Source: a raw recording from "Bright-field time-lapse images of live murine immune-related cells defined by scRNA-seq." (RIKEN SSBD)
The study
The depositors filmed single live mouse cells in bright field, then isolated each with an automated cell picker and profiled it by single-cell RNA sequencing, which gave its type. One set covers three cell lines (T cell, leukemia, hematopoietic progenitor); the other, primary peripheral blood mononuclear cells (CD4+ T, CD8+ T and B cells).

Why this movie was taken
It is one of many such recordings, collected to pair each cell's live images with its sequencing-defined type. This cell is a primary CD8+ T cell. No treatment, stimulus or control is recorded; medium, temperature and substrate are unknown. Imaging was greyscale transmitted light on a Nikon Ti2-E, 20x objective, one focal plane. There is no reporter: brightness is optical contrast and depends on focus. There are 30 frames, 1 min apart, 0 to 29 min. The field is a 32 x 32 µm crop, enlarged 4x (bicubic) from 100 x 100 px to 0.08 µm per pixel, with fixed contrast and no frames dropped or averaged. The crop appears re-centred on the cell in each frame (inferred), so travel across the dish cannot be read. Any other cell in view is of unknown type.

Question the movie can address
What do the cell's outline, size and internal contrast look like over 29 min, and do they change?

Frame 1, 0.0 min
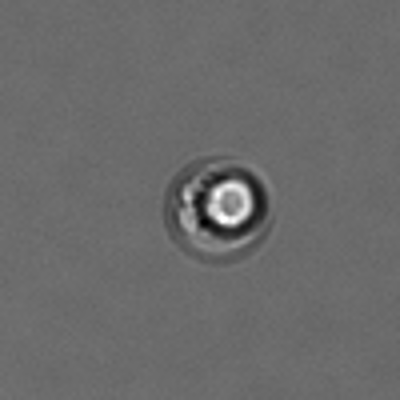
This is a single mouse CD8+ T cell from blood, of the lineage that kills infected or tumour cells once its receptor recognises peptide on MHC class I. Resting T cells are small: a nucleus with condensed chromatin fills most of the cell, leaving a thin rim of cytoplasm with few mitochondria. Beneath the membrane, an actomyosin cortex holds the cell round and supports microvilli. When a T cell polarises to migrate, actin pushes out a front while myosin contracts a rear uropod. No stimulus is recorded here, so the movie asks how much an isolated cell changes its outline and internal contrast before it is picked for sequencing.

The cell now looks compact and mostly rounded, with a strongly refracting body about 6 µm across, as expected for a small, probably unactivated lymphocyte. It is not symmetrical, though: one flank is smooth, while the opposite flank carries an irregular, knobbly margin. This could be ruffles, small blebs or organelles gathered beside an off-centre nucleus; one frame cannot separate these. The bright ring with its grey centre and the faint outer circle are probably largely defocus fringes, so they should not be read as the nucleus and a spread lamella. No neighbour touches the cell, and whether the uneven side moves will show if its cortex is active.

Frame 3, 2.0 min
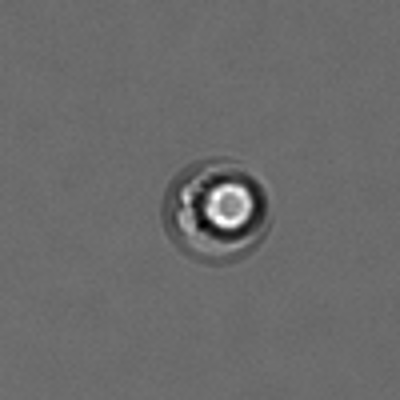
The T cell holds its shape over these two minutes, and that stability says something about the uneven flank. The same two knobs, the notch between them and the dense dark spot beside the lower one keep their form and spacing in every frame. In other cells, a bleb expands for roughly 10 to 30 s and is pulled back over 1 to 2 min, probably by myosin [PMC4632591], and actin ruffles usually turn over about as fast. Freshly cycling blebs or ruffles are therefore less likely here, though 1 min sampling could miss brief ones. A more stable arrangement fits better, such as organelles packed beside an off-centre nucleus or a fixed fold of the surface.

The cell also keeps its orientation to within about 2°, so it is not tumbling freely; it is probably resting on or attached to the dish. The refracting ring and its grey centre stay the same size and shape. No front or uropod forms.

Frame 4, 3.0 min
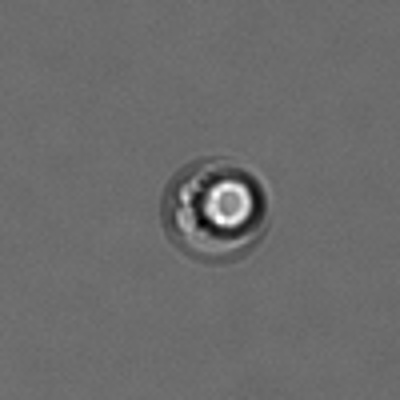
The T cell shows no resolvable remodelling over this minute. The lower knob and the notch above it may look slightly crisper, but their brightness and spacing stay within the frame-to-frame scatter, and the refracting ring's grey centre keeps its area. Actin-driven growth should lengthen the knob away from the cell body, and a shifting organelle should change its distance from the dense spot; neither is seen.

Features a few tenths of a micrometre across are close to the finest detail recorded, so they can seem to sharpen simply because the cell falls differently on the detector. There is thus no evidence here of the cortex adjusting a fold or of organelles moving beside the nucleus. The cell still has no leading edge or uropod.

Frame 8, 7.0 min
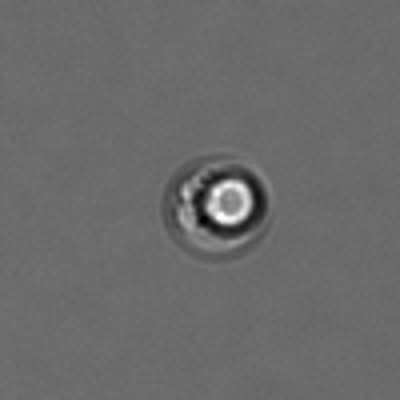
The T cell stays still in form over these four minutes, long enough for a bleb to have grown and retracted at least once. Both knobs, the notch and the dense spot keep their places, and the refracting ring's grey centre is at most a few per cent broader, which is within the usual scatter and gives no sign of swelling. A lasting asymmetry is further favoured, such as organelles beside an off-centre nucleus or a stable surface fold, though bright field cannot show which.

The cell shows no spreading, front or uropod. A resting state could explain that, but this cell looks stiller than resting need mean. Other mouse CD8+ T cells filmed in the same study either crawl with a changing front and uropod or, when round, stir their granular interior from minute to minute. Poor health or firm sticking to the dish must therefore be kept open.

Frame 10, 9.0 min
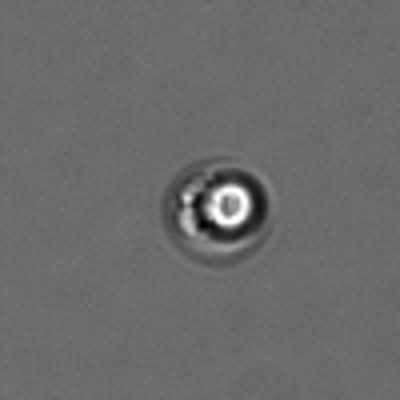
The T cell keeps the same body plan at 9 min while its whole optical appearance changes at once, most simply because its height relative to the focal plane has changed. It is nearly unchanged up to 8 min. By 9 min the refracting ring is brighter and its grey centre has lost about a quarter of its area, both knobs are brighter, the lower one is smoother, and the bumps along the shoulder blur together. The outer outline keeps its size to about 1%, and the refracting body and knobs keep their spacing to within about 0.06 µm.

A nucleus condensing, a knob growing or an organelle moving would alter one part of the cell, not the ring, flank and fringes together. Whether the cell bobbed or the focus slipped cannot be told from one plane. This is the first clear change of the recording, and it shows no protrusion, spreading or polarity.

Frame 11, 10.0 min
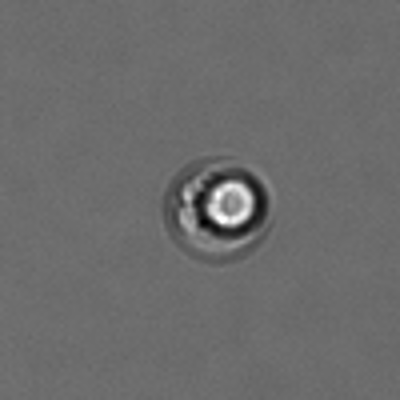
The T cell returns within a minute to its earlier appearance, so the change at 9 min was a brief fluctuation, not the start of polarisation. The refracting ring's grey centre regains its former area, both knobs dim to their former brightness, and the cell now differs from its first eight minutes no more than those minutes differ from one another.

So complete a reversal argues against nuclear condensation, water loss or a cortical contraction, which would probably leave some trace a minute later. A momentary change in the cell's height or the focus remains the simplest explanation. The chain of small bumps trailing from the upper knob is visible again, in the arrangement it has had since the first frame, so it is not newly folded membrane. The dense spot and the two-knob layout also persist.

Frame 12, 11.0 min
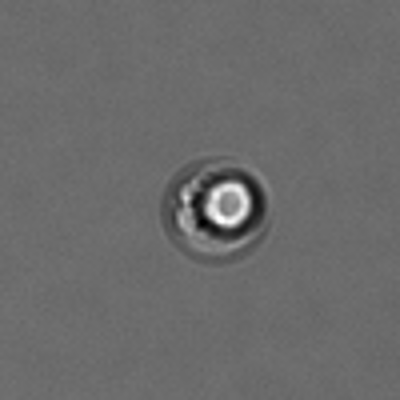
The T cell holds its form over this minute, and the uneven flank shows no sign of active protrusion. The two knobs, the dense spot and the bumps along the shoulder are arranged as they were at the start, so they have already outlasted several typical bleb cycles. A stable surface fold or packed organelles fits better, though slow cortical movement too small to resolve is not excluded.

The refracting ring's grey centre keeps its area, giving no hint of the nucleus or the whole cell swelling. The cell remains rounded, with no spreading, leading edge or uropod.

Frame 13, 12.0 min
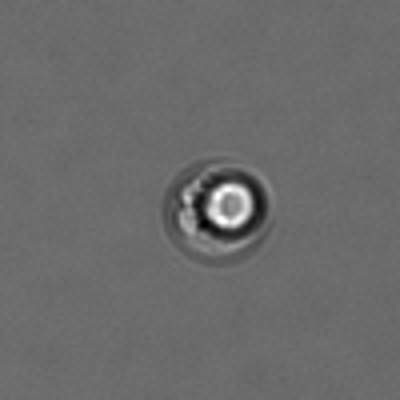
The T cell stays rounded over this minute, with no sign that its cortex is pushing out a front or contracting a rear. Its orientation is as telling as its outline. After twelve minutes it still lies within about 1.3° of its average angle in the plane of the dish, and its turning shows only small jitter with no net direction. By a rough estimate, thermal motion alone should turn a free 6 µm sphere in water by tens of degrees each minute, so the cell is probably tethered to the dish or settled firmly against it.

The knobs, shoulder bumps and dense spot keep their layout, and the refracting ring is unchanged within the usual variation. This persistence favours a stable fold or packed organelles over cycling blebs, though it cannot tell those two apart.

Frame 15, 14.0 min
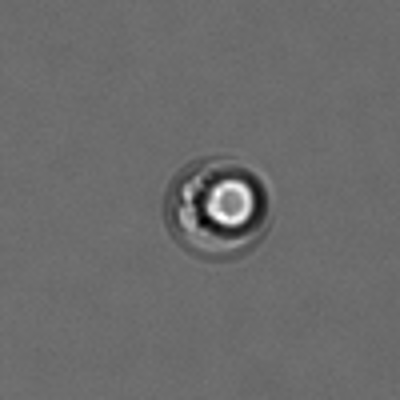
The T cell again shows no new active process in its outline or its uneven flank, at 13 or at 14 min. The dense spot, both knobs and the trailing bumps are displaced together by about 0.2 µm and keep their spacing. This is a shift of the whole cell, or of the crop, rather than cortical flow or organelle transport, which would move some parts relative to others.

That lack of internal movement deserves attention. In Jurkat T cells, vesicles move less after ATP is depleted, because part of their motion comes from ATP-driven mechanical work [PMC7514293]. Here nothing visible jostles from minute to minute. A tightly packed interior or this cell's unfavourable focus could hide such movement, but low metabolic activity or lost viability would also produce it.

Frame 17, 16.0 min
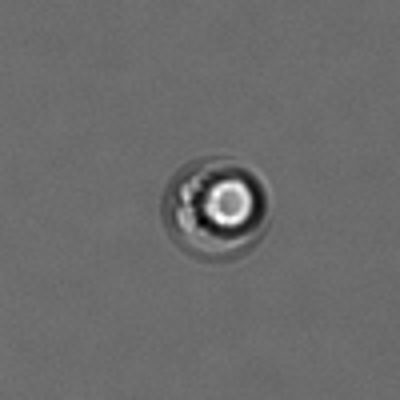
The T cell keeps its rounded body and uneven flank for a sixteenth minute. It is almost unchanged at 15 min, and at 16 min the upper knob, the bump beside it, the lower knob and the dense spot still have the same spacing and brightness within the usual variation. The outer outline is also unchanged, so this is not spreading.

Low temperature or an unsuitable medium becomes a less attractive explanation for this stillness. Another CD8+ T cell, labelled as coming from the same plate, repeatedly remodels its front and uropod, although it may not have been filmed under exactly the same conditions. The cause is therefore more likely to lie in this cell itself, such as a deeply resting state, firm sticking or lost viability.

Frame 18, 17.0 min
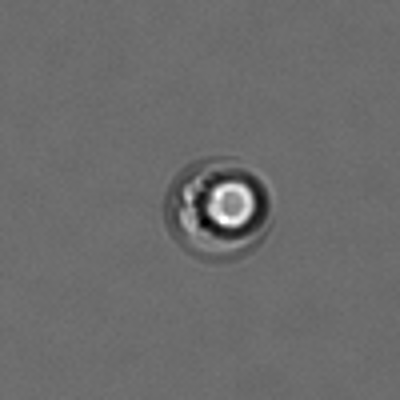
The T cell stays rounded over this minute, keeping the same uneven flank, and no front or rear forms. The gap between the upper knob and its neighbouring bump looks somewhat deeper, but the two do not move apart. A gap this fine can vary with how the cell falls on the detector, and the whole cell is displaced by about 0.2 µm, so neither protrusion nor retraction need be involved.

The dense spot and the bright part of the refracting ring beside it stay in place. Both are near the limits of the displayed contrast, so small changes in their darkness or brightness cannot be used to infer a granule or lipid droplet moving in height. The shared displacement carries all parts together and gives no evidence of crawling.

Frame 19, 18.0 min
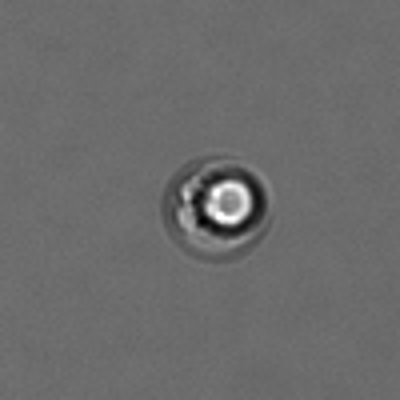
The T cell remains rounded and still, with no directed movement inside it. The gap beside the upper knob looks shallower again, while the knobs and the dense spot have not changed their distances. An organelle carried by motors along microtubules, or a fold drawn in by the cortex, would probably have moved relative to its neighbours. A change in depth that reverses within a minute, without any change in position, fits sampling of a fixed structure or a very slight tilt better.

All parts are displaced together by about 0.2 µm while the outer outline keeps its size, so the cell shows no spreading, front or uropod.

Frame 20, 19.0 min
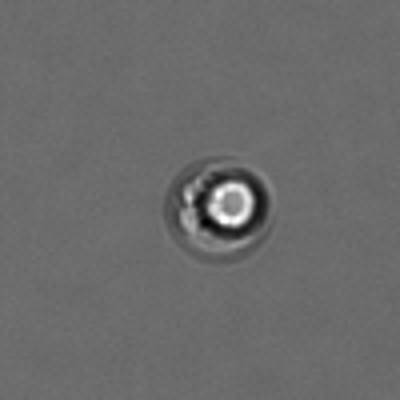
The T cell stays rounded and unpolarised over this minute. The gap beside the upper knob again looks deeper, as at 17 min, but the knob and bump hold their positions. The gap has therefore alternated in depth over the last three minutes while its position held, as expected of a fixed feature recorded near the limit of detail rather than one that is growing.

The refracting ring's grey centre is within its usual range, and the dense spot and lower knob keep their places. Modest flexing of membrane folds by the actin cortex cannot be excluded below this resolution, but nothing here requires it. The outer outline keeps its size, so any such activity is local and small.

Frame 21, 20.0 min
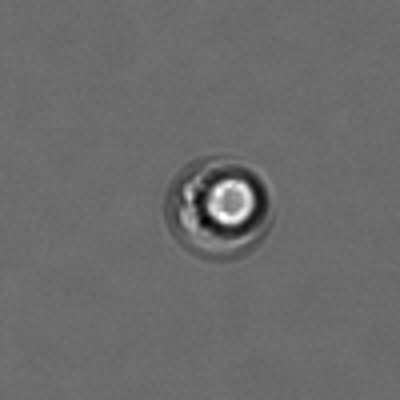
The T cell stays rounded and unpolarised after 20 minutes, with the same uneven flank. The gap beside the upper knob looks shallower once more and the upper knob slightly dimmer, both within the range already seen, while the lower knob and the refracting ring hold their form. The refracting body and the knobs keep their spacing to within about 0.05 µm, too little to show the nucleus or organelles moving.

The asymmetry therefore looks like a lasting feature and not the beginning of a front or uropod. A T cell that had started to polarise would be expected to change its outline well within this time.

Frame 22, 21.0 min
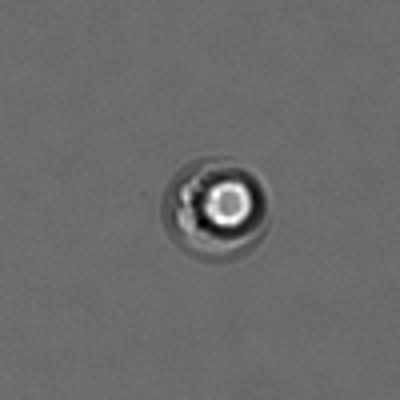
The T cell stays rounded and unpolarised, and the asymmetry of its surface survives another minute. The dense spot remains beside the lower knob, and both knobs keep their spacing as the whole cell shifts by a fraction of a micrometre. That shared displacement again argues against cortical flow or organelle transport, and because the crop is re-centred it cannot be read as crawling. The knobs and the refracting ring are otherwise the same within the usual variation.

A faint speck now lies beyond the knobbly flank, but nothing connects it to the cell. It is more likely a passing particle or a momentary fluctuation than a shed vesicle, since no frame shows the membrane releasing it.

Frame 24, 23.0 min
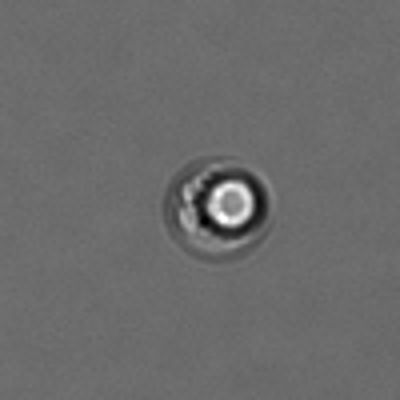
The T cell stays rounded and unpolarised through 22 and 23 min, and the relief of its uneven flank keeps its layout. The upper knob is slightly dimmer at 23 min, near the edge of its usual range, but the gap beside it, the lower knob and the refracting ring show no matching change. An isolated dip in one small spot does not establish that a fold has flexed.

The cell's size also stays steady, which bears on its health. Apoptotic cells typically shrink and condense their chromatin, whereas necrotic cells swell [PMC7723978]; neither is seen in progress here. A cell that died before filming could still look this stable, so steady size does not prove viability.

The speck is already gone at 22 min, which fits a drifting particle or a momentary fluctuation better than something attached to the cell.

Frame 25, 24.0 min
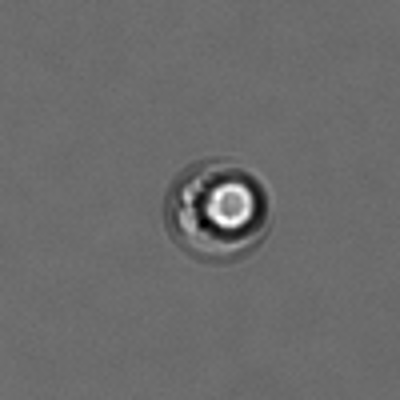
The T cell stays rounded and unpolarised over this minute, with no softening of its flank that could be a retracting bleb or ruffle. The upper knob returns to its usual brightness, the gap beside it is as deep as before or slightly deeper, and the lower knob is unchanged. A true retraction would draw a bump toward the cell body, and none moves.

The refracting ring keeps its brightest patch, next to the dense spot, and its grey centre keeps its area. The dense spot, knobs and outer outline are displaced together by less than 0.2 µm and keep their spacing, giving no sign of organelle transport, spreading or a leading edge.

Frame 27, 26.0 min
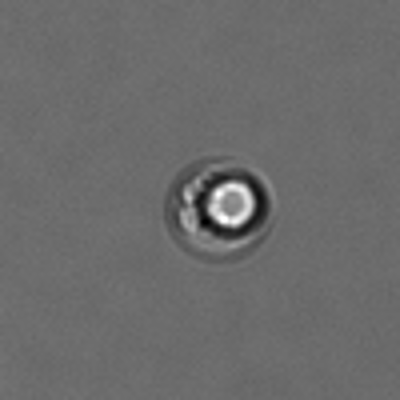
The T cell remains rounded and unpolarised through 25 and 26 min, and its refracting body stays in register with the knobby flank. The distance between them varies by only about 0.03 µm, no more than earlier in the recording, so there is no evidence that the nucleus has shifted in the cytoplasm or that the cell has tilted as a distinct event.

The gap beside the upper knob is among its deepest at 25 and 26 min, and the lower knob shows a faint darker core at 26 min. Both are small differences in the finest detail, close to the frame-to-frame variation, and neither structure moves. They are compatible with lasting folds or packed organelles rather than new blebs. The refracting ring and the outer outline keep their size, arguing against swelling or spreading.

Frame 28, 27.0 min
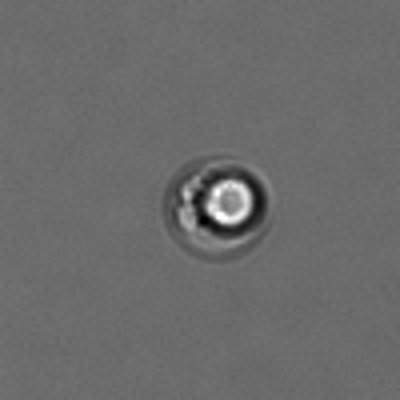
The T cell stays rounded and unpolarised over this minute, and the spacing between its refracting body and the knobby flank is again unchanged within about 0.03 µm. Rocking of the cell or wobble of its nucleus is therefore not detected as an event here; any such movement is smaller than the recording can establish.

The lower knob's faint darker core is less marked and the gap beside the upper knob is a little shallower, both differences near the usual variation. Because the structures stay where they are, this is not a fold retracting. The dense spot, both knobs and the outer outline persist, with no spreading or leading edge.

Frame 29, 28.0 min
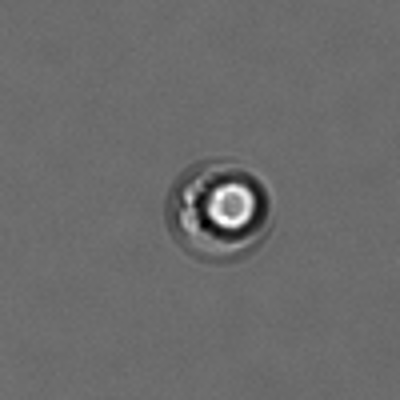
The T cell stays rounded and unpolarised, and its knobby flank forms no protrusion. The bump beside the upper knob, the indentations along the shoulder and the lower knob are unchanged within the usual variation. No darker core distinctly returns in the lower knob, so there is no recurring event here to explain.

The refracting ring, dense spot, knobs and outer outline shift together by about 0.3 µm, nearly one original pixel. The cell also turns by less than 1°, well inside its jitter throughout the recording. Small reversible wobble of this kind suits a body held at its contact with the dish, and it needs no motor activity. The nearly unchanged outline argues against spreading.

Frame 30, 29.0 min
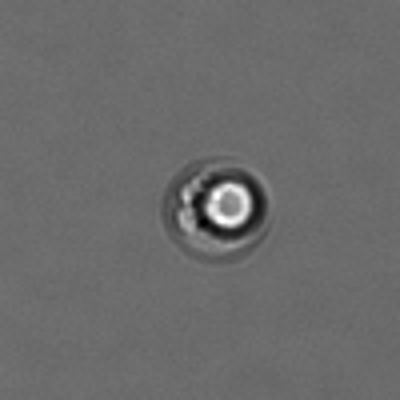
The T cell ends the recording as it began, rounded and unpolarised, with the same uneven flank. Over this last minute all parts shift together by about 0.2 µm and keep their spacing, and the knobs and refracting ring are unchanged within the usual variation.

Across 29 minutes the dense spot, both knobs and the shoulder bumps have persisted, and the only clear change was the brief whole-cell optical shift at 9 min. That favours a lasting asymmetry, probably folded membrane or organelles beside an off-centre nucleus, over cycling blebs, although small cortical movements could be hidden at 1 min sampling. The outer outline ends within about 1% of its starting size, a difference that slow focus drift could produce. The cell never visibly spread, swelled or formed a front or uropod. A resting CD8+ T cell could look like this, but other T cells in the study, including a CD8+ cell from the same plate, reshape or stir their contents each minute, so firm sticking or lost viability is a serious alternative.

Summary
A blood CD8+ T cell patrols for peptide on MHC class I. At rest it is small, mostly nucleus, and held round by an actomyosin cortex. When it polarises, actin pushes out a front and myosin contracts a rear uropod.

This cell did neither visibly. From 0 to 29 min it stayed rounded, with one smooth flank and an opposite flank carrying two knobs, a notch, shoulder bumps and a dense spot. The one clear change came at 9 min: the refracting ring's grey centre lost about a quarter of its area and the knobs brightened, then everything returned by 10 min. A brief change in cell height or focus explains that best. Other differences in fine relief were close to frame-to-frame variation and show no separate event. The cell's orientation stayed within about 1.3° of its average. Small cortical movements remain possible. Such stillness could be rest, but it is unusual beside five other cells from the study (three CD8+, one CD4+ and one B cell), which all reshaped or stirred their contents each minute. One of those CD8+ cells came from the same plate, so cold is a weaker explanation than firm sticking or lost viability.

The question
The movie answers this partly. The outline is round with one knobbly side, and its apparent size changes by only about 1% from start to end, which focus drift could produce. The refracting body is about 6 µm across, close to the 6.6 µm sphere implied by the mean volume of mouse blood CD8+ T cells [PMC5532204]. Defocus fringes extend to about 9 µm, so the true cell edge and volume are uncertain.

Internal contrast is a bright ring with a grey centre, plus the persistent dense spot. Apart from 9 min it barely changes: after alignment, images a minute apart correlate at about 0.99, against about 0.3 to 0.7 in the comparison cells. One focal plane cannot separate internal movement from tilt or focus, and re-centring hides migration. Events shorter than 1 min could be missed.

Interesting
1. The knobbly flank lasts 29 min. It could be organelles beside an off-centre nucleus, a surface fold, a remnant uropod or attached platelets or debris. I am confident that it persists, but not of its identity. Nuclear, membrane, centrosome and CD41 (platelet) labels with z-stacks would separate these.

2. The cell keeps its orientation. By a rough estimate, thermal motion should turn a free 6 µm sphere in water by tens of degrees per minute, so it is probably tethered or resting against the dish. I am moderately sure; an off-centre mass or viscous medium could also hold it. Interference reflection imaging and a non-adhesive coating would test this.

3. The interior looks frozen. In Jurkat T cells, vesicle motion falls when ATP is depleted [PMC7514293], so low energy or death could explain it; so could a focus that hides fine texture. The sequencing-defined type shows that usable RNA remained, not that the cell was healthy. A viability dye, a mitochondrial potential dye and fast z-stacks with fixed beads would separate these.

